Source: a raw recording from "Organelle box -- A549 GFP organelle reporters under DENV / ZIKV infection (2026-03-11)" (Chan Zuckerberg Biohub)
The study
Live A549 human lung adenocarcinoma cells, each well carrying one GFP-tagged organelle marker, were imaged in 3D every 6 h on a spinning-disk confocal in two uninfected wells, a dengue-virus well and a Zika-virus well. The collection allows organelle reporters and label-free cell appearance to be compared across these conditions.

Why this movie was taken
It is one of 9 fields from Zika well D3 with this marker; nobody chose it for what it shows, and it may be uneventful. Left: GFP-tagged PNPLA2, a marker for lipid droplets, as the archive's maximum projection, which may not span the whole cell depth (gamma 0.7, fixed contrast; the brightest parts can saturate). Right: label-free phase of the same field, one plane, reconstructed from brightfield. 0.353 µm per pixel. Four frames, at 0, 6, 12 and 18 h after the first; filming began an unspecified few hours after virus was added, and the dose is not given. No channel shows which cells are infected. Cells can move, divide or detach unseen between frames. Bleaching, drift and focus are uncorrected. Fields of one well may overlap and are not independent replicates.

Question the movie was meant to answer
In a Zika-virus-exposed well, do the PNPLA2-GFP signal and the cells' number, shape and phase appearance change over 18 h, and if so how?

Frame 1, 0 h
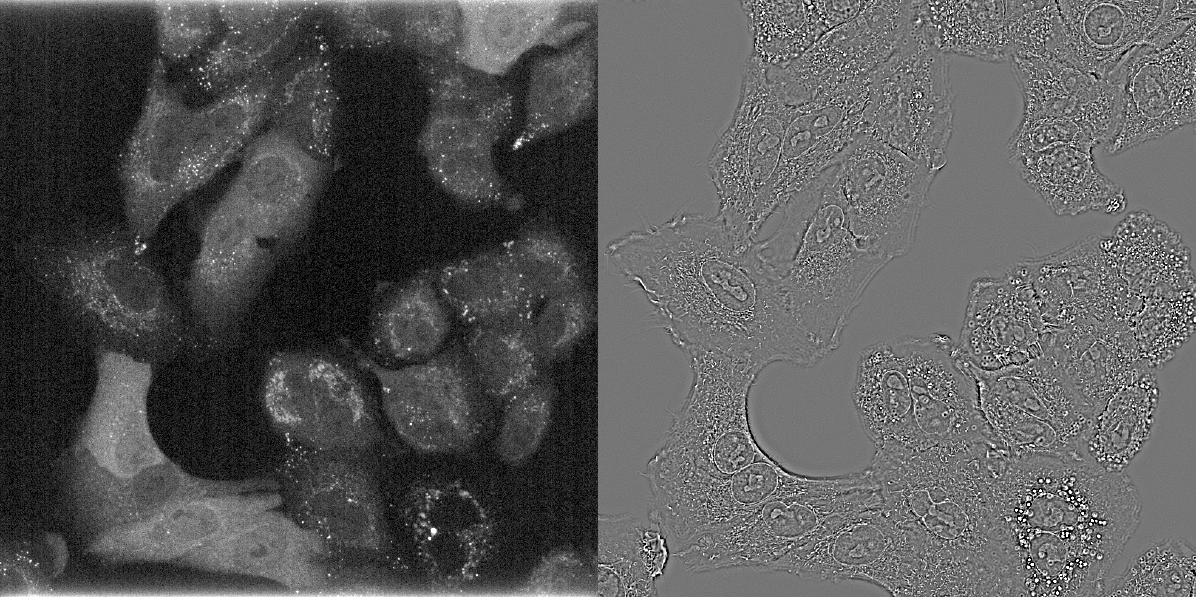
These A549 cells store fatty acids as triglyceride in lipid droplets, which bud from the ER, and PNPLA2 (ATGL) is the lipase that starts breaking that store down. Working from the droplet surface, it releases fatty acids for membranes, signalling or mitochondrial oxidation. Flaviviruses replicate on remodelled ER, and in other work the dengue capsid protein gathers on droplets (PMC2760139) and infection alters droplet turnover, so the experiment asks whether Zika exposure shifts PNPLA2 or cell health.

The cells are already some hours past virus addition, so this is not an uninfected baseline. Most are flat, spread and joined in islands with clear nuclei and nucleoli, so there is no widespread rounding or loss. PNPLA2 varies between neighbours: some cells hold it mostly diffuse, probably cytosolic or ER-associated, while others gather it into scattered puncta consistent with droplets. In one cell it is packed into crescents beside the nuclear region. Another stands out in phase for large refractile vesicles crowding its two apparent nuclei, with fluorescent puncta in the same zone. Its nuclei and cytosol are barely brighter than empty substrate, so it expresses little diffuse reporter. The vesicles may be enlarged droplets, vacuoles or lysosome-related bodies, and the puncta may be PNPLA2 or autofluorescence. Such differences could reflect reporter expression, nutrition or cell-cycle stage as easily as infection, which nothing here identifies.

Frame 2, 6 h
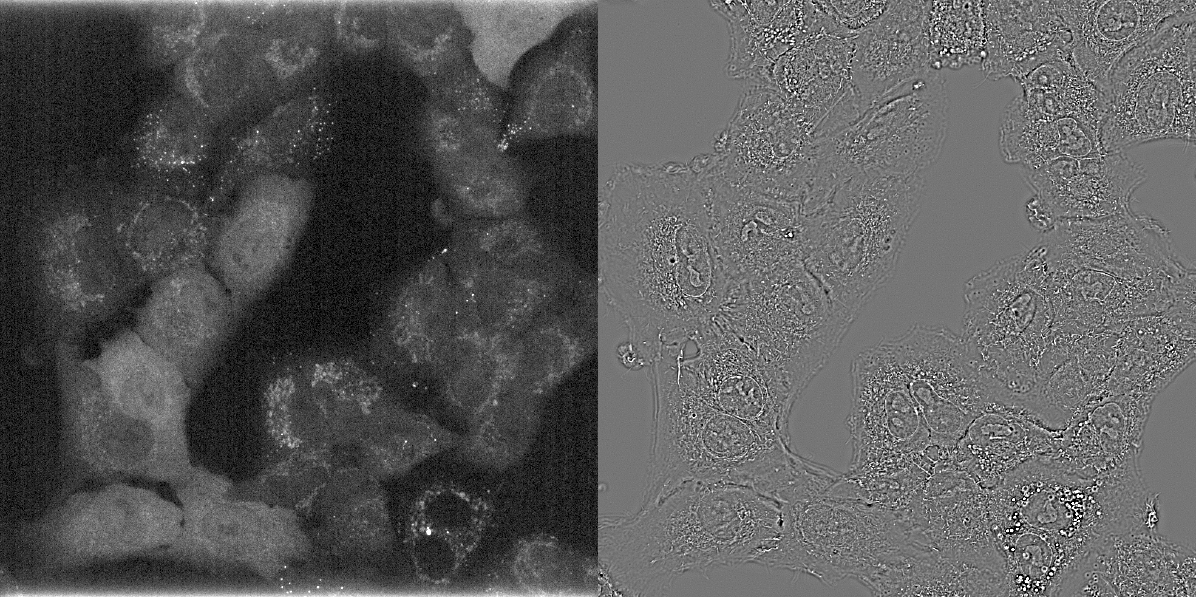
The cells keep migrating and remodelling their contacts, and the upper and lower right-hand islands now meet across a former gap. The cells stay broadly attached and spread, so the Zika-exposed well shows no widespread cytopathic effect yet. In other work A549 monolayers infected at about one infectious unit per cell began to lose contact and round at around 24 h (PMC9431523), so this is not evidence against infection.

PNPLA2 has shifted in many cells from bright, scattered puncta toward finer perinuclear clusters or a diffuse pool, and summed punctate signal per cell-covered area is roughly half its earlier value. In the right-hand island, conspicuous refractile granules have also become sparser. Together these could mean that cells are consuming or redistributing lipid droplets, releasing lipase from their surfaces. The loss is not universal, since a cell at the upper-left margin holds many sharp puncta. Puncta in the vesicle-rich cell also dim by about a third, so a small focus shift probably exaggerates the change, and it is not specific evidence of viral lipolysis.

The crescent-bearing cell area persists, its PNPLA2 clusters capping opposite sides of what phase shows as paired nuclei, either one binucleate cell or two close daughters. The vesicle-rich cell also keeps its large refractile bodies and surrounding puncta, so its unusual state is sustained, not a brief event.

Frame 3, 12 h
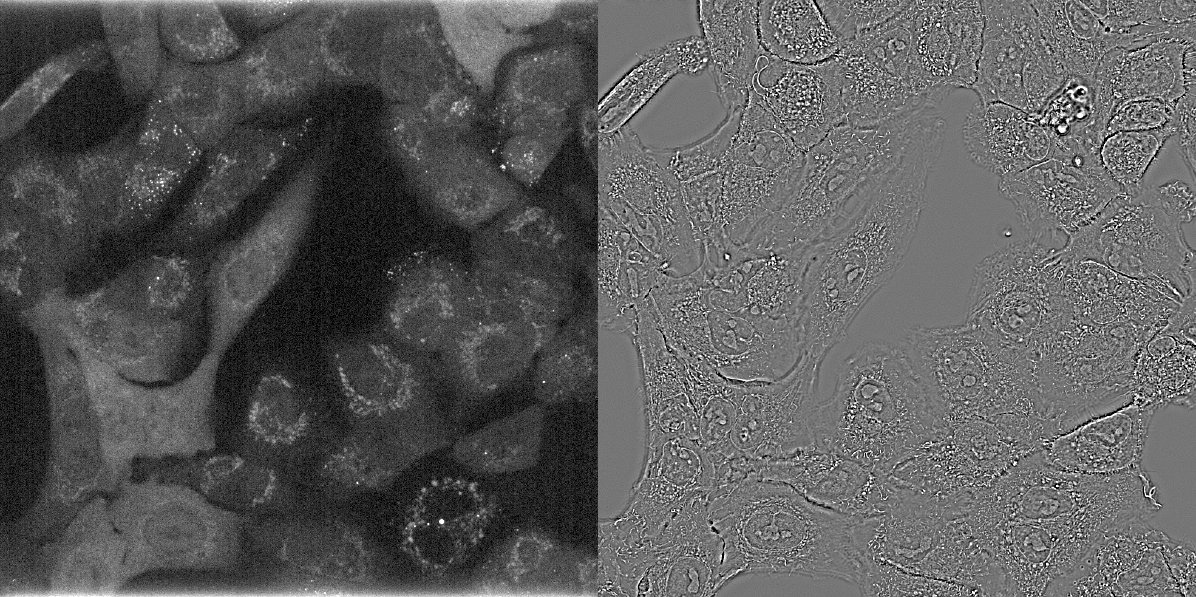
The cells are still moving and reshaping, with no sign of widespread Zika-driven rounding or detachment. One diffuse-PNPLA2 cell beside the central gap stretches from an oval into a tapered spindle, and an elongated cell now occupies the formerly empty upper-left space. At the upper right, where one large cell lay at 6 h, three now sit together, two of them compact and closely apposed. These may be recent daughters, although cells arriving from outside would look the same.

PNPLA2 does not continue toward uniform dispersal. The upper-left cell still carries many sharp puncta, while others hold reticular or ring-like perinuclear signal, so droplet storage and breakdown are probably balanced differently in each cell. Punctate signal recovers partly across the field, but puncta in the vesicle-rich cell brighten in step, so new droplet formation need not be involved.

The paired nuclei flanked by PNPLA2 crescents now appear to lie in two separate cells, each with its own perinuclear ring, favouring close neighbours or daughters over a binucleate cell. The vesicle-rich cell keeps both nuclei, dark against a similar number of puncta, but phase no longer shows its large refractile bodies. Its nuclei and nucleoli are sharp, so the bodies have probably shrunk or dispersed, though some may lie outside the plane. The puncta outlast them and are probably not their surface coat. A new refractile, blebbed cluster at upper right may be a dying cell or debris, a local event that cannot be tied to infection.

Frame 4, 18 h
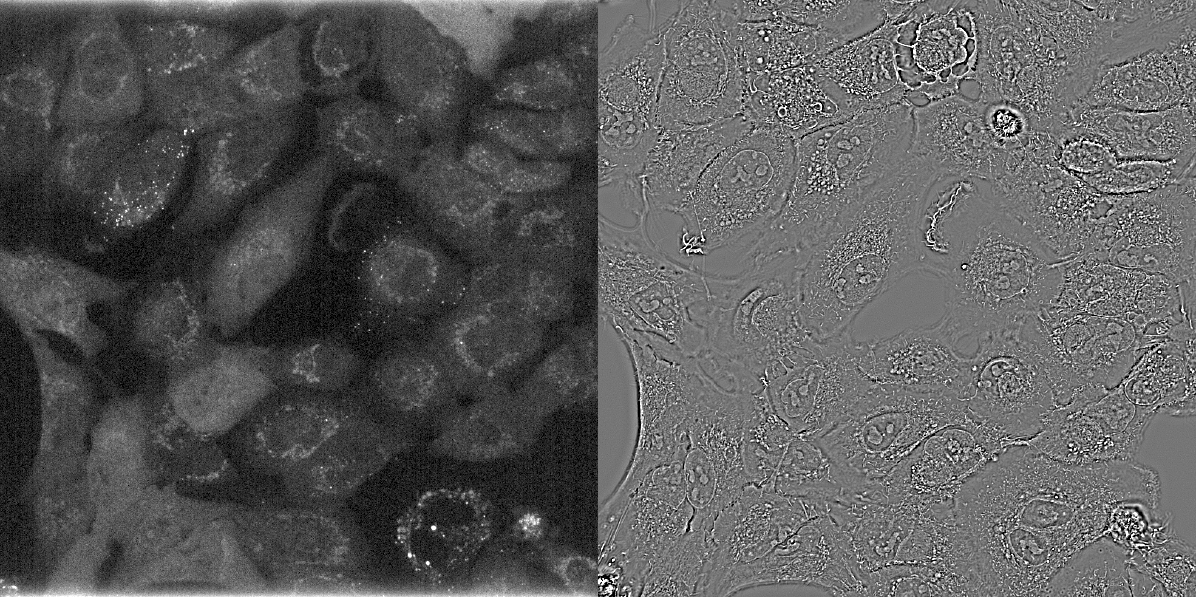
Most A549 cells remain attached and keep spreading, and the central gap narrows as its diffuse-PNPLA2 spindle cell shortens and broadens. Local damage is more evident than at 12 h. A cell near the top, where a flat one lay at 12 h, is now compact, keeps a PNPLA2 arc, and is surrounded by clear pockets with refractile walls. The pockets hold much less reporter than the cell body, so they are probably swollen vacuoles or spaces left as the cell pulls away from its neighbours, not cytosol-filled blebs. Compact refractile bodies and a thin refractile crescent with faint PNPLA2 lie elsewhere, probably dying or retracting cells and remnants. Zika could cause such changes, but crowding or ordinary turnover could too, and no infected cell is identified.

PNPLA2 stays heterogeneous. The upper-left cell keeps sharp droplet-like puncta, now gathered toward one end and along one flank, while several neighbours retain perinuclear, ER-like networks or diffuse enzyme. The vesicle-rich cell still has two dark nuclei ringed by puncta, and a shrunken body beside it is bright with PNPLA2, probably from compaction. Its puncta have regained almost their 0 h brightness, while punctate signal across the rest of the field is about half its 0 h level per cell-covered area. Focus or bleaching alone therefore cannot easily explain the lasting loss. Over 18 h most cells end with less lipase in bright puncta, unevenly and with limited local damage.

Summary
A549 cells store triglyceride in ER-derived droplets, and PNPLA2 (ATGL) acts at the droplet surface to release fatty acids. At 0 h, already hours after Zika exposure, neighbouring cells differed: some held PNPLA2 in bright puncta, others mostly diffuse. By 6 h many cells had lost scattered puncta in favour of finer perinuclear clusters, and the right-hand island had fewer refractile granules. A small focus shift probably exaggerated that drop, and the signal partly recovered at 12 h, but by 18 h punctate PNPLA2 was again about half its starting level per cell-covered area. Droplet-like puncta, perinuclear rings or networks and diffuse enzyme persisted side by side. This fits cells balancing storage and breakdown separately, although reporter level probably contributes.

The cells kept migrating and spreading, so islands met by 6 h and open space shrank through 18 h. One refractile, blebbed cluster appeared at 12 h. By 18 h there were several compact bodies and one compact cell ringed by clear pockets, consistent with local death, vacuolation or retraction while most cells stayed attached.

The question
The movie answers it partly. Punctate PNPLA2 falls over 18 h, unevenly from cell to cell, without a uniform loss. Two other fields of this Zika well fall similarly: across the three, punctate signal is 44-56% of its start at 6 h and 27-47% at 18 h. One dengue field reaches 39% at 18 h, while one field from each of two uninfected wells keeps 67-76%. That is suggestive only, because there is one well per virus and the uninfected fields are sparser. In other work Zika shrank droplets in hepatoma cells (PMC9667116) but increased them in neural cells (PMC9992922), so neither direction is diagnostic.

Visible nuclei rise from roughly 30 to roughly 45, and cells cover about 77% of the field at 0 h and 97% at 18 h. Migration could explain this, and division is plausible but no mitosis was caught. Uninfected fields also fill in, so cell growth and spreading are not blocked here. Most cells remain flat; damaged-looking cells or remnants are most evident at 12 and 18 h. Pocket-ringed cells also appear at 18 h in another Zika field and the dengue field, not in the two uninfected fields, but those are less crowded. Without an infection marker, none of these changes can be attributed to Zika.

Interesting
1. The vesicle-rich cell keeps two nuclei and a similar number of puncta through 18 h, but its large refractile bodies, present at 0 and 6 h, are gone from phase by 12 h although its nuclei are in focus. The puncta are therefore probably not the coats of those bodies. Its diffuse signal is close to background, so they may be lysosomal autofluorescence. Confidence is moderate that the two structures differ, low on identity; neutral-lipid and LAMP1 staining, phase z-stacks and an untagged control would separate these.

2. Diffuse-PNPLA2 cells occur in every frame, and the one beside the central gap stays diffuse while changing shape. This could reflect few droplets, or reporter expression exceeding droplet binding sites. The persistence is moderately certain, the cause unknown. Oleate loading with a lipid dye, and comparison with endogenous PNPLA2, would test it.

3. Refractile granules thin out in the right-hand island between 0 and 6 h as puncta fade, which could reflect a shared episode of lipolysis or lipophagy. Confidence is low for the speed, since focus mimics part of it, but moderate that bright puncta are fewer by 18 h. Lipid-dye imaging every few minutes, with and without ATGL inhibition and virus, would test it.

